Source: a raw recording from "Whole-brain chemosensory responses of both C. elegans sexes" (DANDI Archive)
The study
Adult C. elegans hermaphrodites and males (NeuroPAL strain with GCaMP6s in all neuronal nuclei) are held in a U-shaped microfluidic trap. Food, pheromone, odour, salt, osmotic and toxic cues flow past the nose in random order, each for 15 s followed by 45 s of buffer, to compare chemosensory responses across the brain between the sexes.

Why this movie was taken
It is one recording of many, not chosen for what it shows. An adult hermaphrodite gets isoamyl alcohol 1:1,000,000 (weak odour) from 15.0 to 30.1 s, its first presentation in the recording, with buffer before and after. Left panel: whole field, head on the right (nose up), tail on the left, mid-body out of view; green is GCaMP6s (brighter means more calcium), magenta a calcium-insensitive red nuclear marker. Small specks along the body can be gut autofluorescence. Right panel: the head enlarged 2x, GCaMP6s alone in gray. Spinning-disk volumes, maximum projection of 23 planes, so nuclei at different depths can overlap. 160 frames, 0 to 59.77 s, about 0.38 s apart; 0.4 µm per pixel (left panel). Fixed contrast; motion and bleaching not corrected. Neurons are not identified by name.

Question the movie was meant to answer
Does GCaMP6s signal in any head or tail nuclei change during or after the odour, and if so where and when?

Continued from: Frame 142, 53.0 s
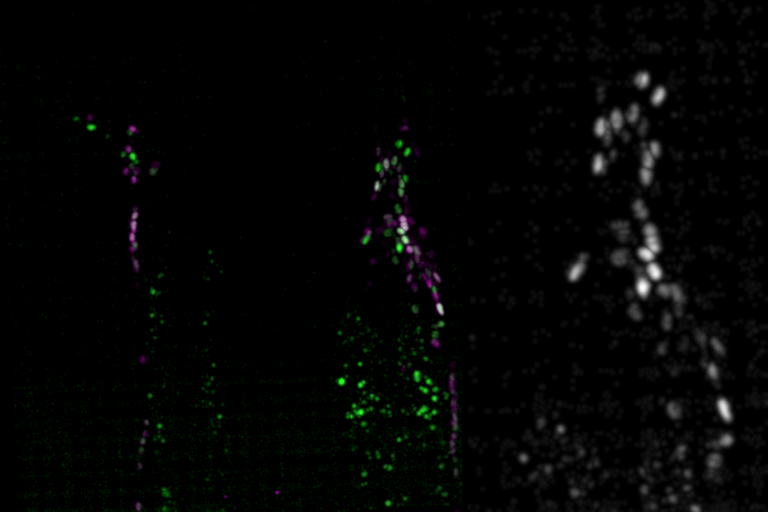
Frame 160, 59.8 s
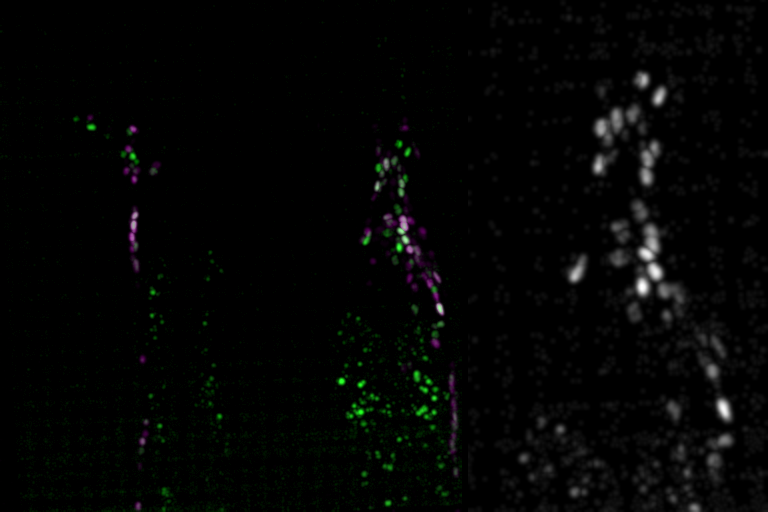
The worm ends the recording with its motor network back in a state like the one before the odour. Head nuclei hold their plateau, and the two end nuclei of the row near the tail and a cord nucleus toward the mid-body gain about 40 to 60% more. The two bodies beside the middle group also start to climb from about 54 s, without odour, to about their level just before the pulse. Part of their rise during the odour was therefore probably a ramp tied to this state, although that ramp now stays far below its odour-period peak.

Across the minute, many head and cord neurons rose before odour, fell during and after it, and rose again, while a smaller set did the reverse. This is a command-state cycle and is not clearly locked to odour onset or removal.

The two bodies remain the best odour candidate. No AWC drop or rebound is resolved, but AWC and AWA respond at similar concentrations in other work (PMC6894930), so failure to find them here may reflect visibility as much as dose.

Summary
Amphid sensory neurons sample chemicals at the nose and pass graded signals through interneurons to motor neurons. In other work, isoamyl alcohol inhibits tonically active AWC, which can rebound on removal, and activates AWA in a graded way (PMC6894930). The same network also cycles between command states without any stimulus.

That cycle dominates this movie. In buffer (0 to 15 s) the hermaphrodite's bright trail nucleus, a nucleus at the back of the anterior group and the row near the tail rose to a plateau. The tail row began to fall soon after odour onset (15.0 s), and the head switched down from about 24 to 26 s, while the odour was still on. The nose-side middle row fell to less than a third of its earlier level and the bright trail nucleus to about 60%, with a minimum near 40 s. A smaller set rose as these fell. From about 41 to 47 s the head returned to its first state, and the tail row followed from about 46 to 60 s. A nucleus between the bright middle trio gave one threefold transient, peaking at about 27 s. The pair beside the trio and several tail ganglion nuclei stayed nearly level.

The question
Yes, GCaMP6s signal changes in many head, cord and tail-row nuclei, but most changes are not tied to the odour. The first rise came before the odour, the fall began several seconds before removal, and the second rise began 10 s or more after it. The best ON candidate is a pair of touching nuclei beside the middle group. Their slow rise steepened at about 15.4 s, reached about two and a half times their level before the odour at about 25 s, and returned to rest by about 33 s. However, they were ramping before odour, turned down before removal and ramped weakly again from 54 s in buffer, so they may be state-linked. No AWC-like drop or rebound is resolved. One presentation cannot separate odour from the spontaneous cycle.

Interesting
1. Head and posterior cord neurons switch together, with an opposed set moving the other way. I am confident of the change because the worm hardly moves and adjacent nuclei stay flat. The command direction is unknown. NeuroPAL identification of cells such as AVA and RME would settle it. Other worms in this dataset switched at other times, which also argues against odour locking.

2. The two bodies beside the middle group could be odour-responsive sensory neurons or interneurons. Confidence is low to moderate. Repeated pulses falling at different phases of the command cycle, with cell identities, would separate a response from a ramp.

3. The red-marker channel, described as calcium-insensitive, follows the same cycle, often more strongly than the GCaMP6s channel, and the same happens in other recordings of this dataset. I am confident of the pattern but not its cause: the channels may be exchanged or mixed. Until that is checked against the raw channel order and filters, a green-to-red ratio would hide real activity, and a red change should not be read as motion.

